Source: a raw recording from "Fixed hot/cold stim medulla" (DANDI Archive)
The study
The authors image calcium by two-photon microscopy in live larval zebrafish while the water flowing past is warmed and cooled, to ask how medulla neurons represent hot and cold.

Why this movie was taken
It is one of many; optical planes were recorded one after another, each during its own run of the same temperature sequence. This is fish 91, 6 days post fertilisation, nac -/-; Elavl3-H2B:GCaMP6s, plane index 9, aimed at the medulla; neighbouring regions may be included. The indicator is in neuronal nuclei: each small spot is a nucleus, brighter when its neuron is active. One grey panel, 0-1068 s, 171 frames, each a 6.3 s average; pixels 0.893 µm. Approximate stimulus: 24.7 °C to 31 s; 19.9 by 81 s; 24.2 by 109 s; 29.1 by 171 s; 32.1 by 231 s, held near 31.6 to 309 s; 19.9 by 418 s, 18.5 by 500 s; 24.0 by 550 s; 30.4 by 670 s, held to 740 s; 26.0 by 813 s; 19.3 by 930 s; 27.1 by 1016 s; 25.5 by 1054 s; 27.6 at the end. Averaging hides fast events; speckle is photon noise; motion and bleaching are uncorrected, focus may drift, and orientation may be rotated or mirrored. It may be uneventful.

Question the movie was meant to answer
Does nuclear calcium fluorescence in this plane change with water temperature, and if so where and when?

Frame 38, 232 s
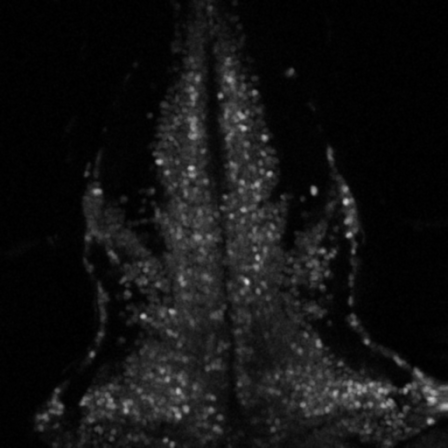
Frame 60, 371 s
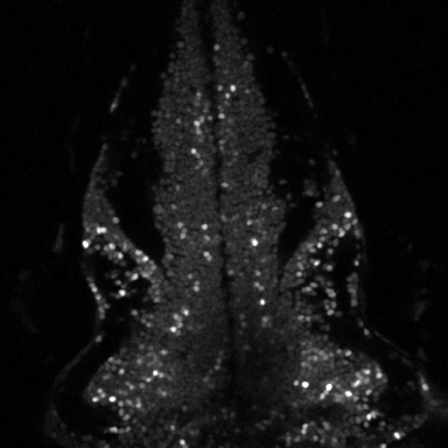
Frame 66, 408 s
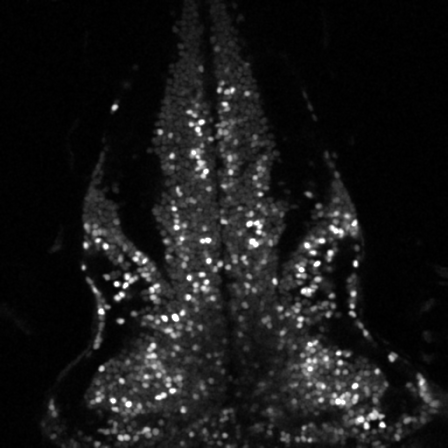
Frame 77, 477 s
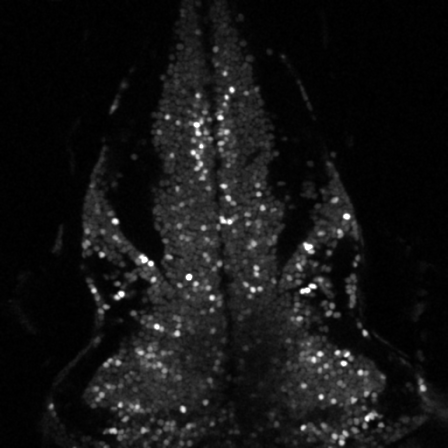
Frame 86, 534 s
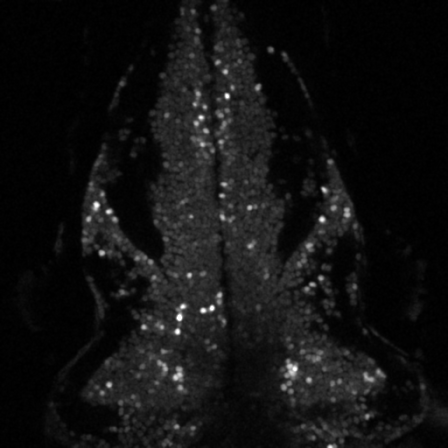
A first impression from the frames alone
Two roughly mirror-placed rostral midline rows seem to exchange activity, like a slow left-right switch. Seen: the row in one half is bright at 119-151 s and 578-635 s while no bright oblique row shows opposite. At 182, 333 and 1011-1068 s a faint to moderate oblique row shows in the opposite half while the first is dim or absent. Some pairs have similar tissue outlines (151 or 578 s against 1037 s; 609 s against 182 s), so depth alone is a weaker explanation. The notes follow only the first row, as a neutral-water cell group. Exchanges bracket the 157 s and 1005 s bursts, but the first row is bright both before and after the 547 s burst, so movement does not always flip it. Established: larval zebrafish have a rostral hindbrain circuit with persistent, alternating left-right activity that biases turning and is temperature sensitive. Inference: these rows could belong to it or to a similar circuit, with state depending on thermal history. The second row is dim and at 1062 s both are weakly visible, so exclusivity is unproven.

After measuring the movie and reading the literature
Opposing midline hindbrain cells swap sides with temperature
In one young zebrafish, a few nuclei left of the hindbrain midline were bright in mild water and a few on the right in warmer water, and this order recurred in a separate run one plane away and partly in another, but whether the two sides are a true switch or just two temperature-tuned groups is untested.

Larval zebrafish keep slow left and right states in the front of the hindbrain that bias turning. The first reader suggested that two rows of nuclei beside the midline exchange activity in this way, but could not rule out focus drift.

What cannot be tested comes first. Without tail, eye, volumetric or perturbation data, neither mutual inhibition nor circuit identity can be shown. The analysis concerns a handful of nuclei in one fish.

The exchange itself is seen. In plane 9 the left row is bright at about 113-151 and 571-634 s, the right row at about 170-207 and 1011-1068 s. In depth-matched frames the chosen rows are opposed (r = -0.72). That figure is inflated by choosing alternating cells; an unselected measure gives -0.32 to -0.46. A held-out test is fairer: cells chosen on the first two epochs kept their preference in the last two in 8 of 10 cases, against 35 of 93 elsewhere. Small residual depth differences remain.

Separate runs change the interpretation. In plane 10, 7 of 8 paramedian cells kept their preference (6 with the expected side, 1 opposite), and in plane 11, 5 of 7. Some are probably the same neurons seen again. The order of sides thus recurs in plane 10 and partly in plane 11, which a free-running oscillator should not do. Side agreement survives removal of depth components for planes 9-10 (0.46) and 10-11 (0.31), but not 9-11 (0.14).

Several results go against a strong claim. Unselected left and right signals are not opposed at matched depth in plane 10 and rise together in plane 11. Depth predicts side in both. Plane 11 does not turn right at the end. Two other fish do not clearly repeat it. Within epochs the opposition is weak, so two independent temperature-tuned groups explain the data as well as a switch. A burst at 540 s does not change the side.

The best reading is therefore narrow: a real opposed pattern whose side follows the temperature sequence, left in mild water reached from cold and right at about 27-29 C. A role for thermal history is suggested by few passages. Averaging cannot produce it; focus shift in a single uncorrected plane is the main artefact left.

The nearest opened paper, PMC10171858, reports temperature-dependent spontaneous alternation at constant baths. What may be new is a side that recurs at the same stage of a thermal sequence. The heading network is another candidate. The dataset record mentions no such finding, and no paper was found.

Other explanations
1. Focus drift. For: the tissue moves with temperature the same way in each run; side is predictable from depth in planes 10 and 11 (0.56, 0.66); residual local mismatch in plane 9. Against: 0.17 in plane 9, opposite states at similarity 0.91, and plane 9-10 agreement survives removal of depth components (0.46). About 20% as main cause overall; lower in plane 9, open in plane 11.
2. Free-running ARTR oscillation coinciding with ramps. For: slow, mutually exclusive, temperature-sensitive in print. Against: side order repeats in plane 10 and partly plane 11. About 10%.
3. Other (eye or body movement artefact, chance among few epochs): about 15%.
Within the real signal, the mechanism is open: two temperature-tuned groups, one per side, without interaction (about 45%, favoured by weak within-epoch opposition); ARTR-like left/right state driven by temperature (about 30%); rhombomere-1 heading bump moved by turns (about 25%; side changes follow the 157, 641 and 1005 s bursts but the 540 s burst does not flip the side).

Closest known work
Nearest: PMC10171858 (opened), ARTR recorded at constant baths of 18-33 C. Same: slow left/right alternation altered by temperature; both sides active for longer in the cold and inactive for longer in warmth. Differs: spontaneous. Left as new: a side that recurs at the same stage of a warming/cooling sequence, in one fish.
PMC4841782 (opened): ARTR in rhombomeres 2-3, medial and lateral clusters, suggestive mutual inhibition; swim-linked decay of 5-10 s; the passages read do not concern temperature.
PMC10166860 (opened): rhombomere-1 heading bump, persistent, anticorrelated partners, moved by turns; ring geometry not shown here.
PMC12803470 (opened): three-state models of ARTR at several bath temperatures; no ramp-locked side in the passages read.
PMC5608914 and PMC8456632 (found, abstracts only): self-oscillating hindbrain population; bath temperature and exploration.

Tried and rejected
Whole-movie row correlation (-0.25) mixes depths and hot and cold periods. Bursts as a sufficient trigger: rejected, the 540 s burst leaves left active in planes 9 and 10. Temperature alone: same-temperature frames predict side only at 0.38-0.46. A fixed lateral ARTR partner: lateral cells follow weakly or inconsistently. Depth-matched opposition of unselected signals outside plane 9: absent in plane 10, reversed in plane 11. Saturation negligible (0.05% of pixels). A check was a failed script with no result. The side index has a left bias because right medial tissue is darker.
Could processing make it? No projection; 6.3 s averaging hides fast alternation and blurs motion but cannot create 40-90 s opposite states. A single uncorrected plane can, through focus shift, make cells appear or vanish; that is the main remaining artefact.

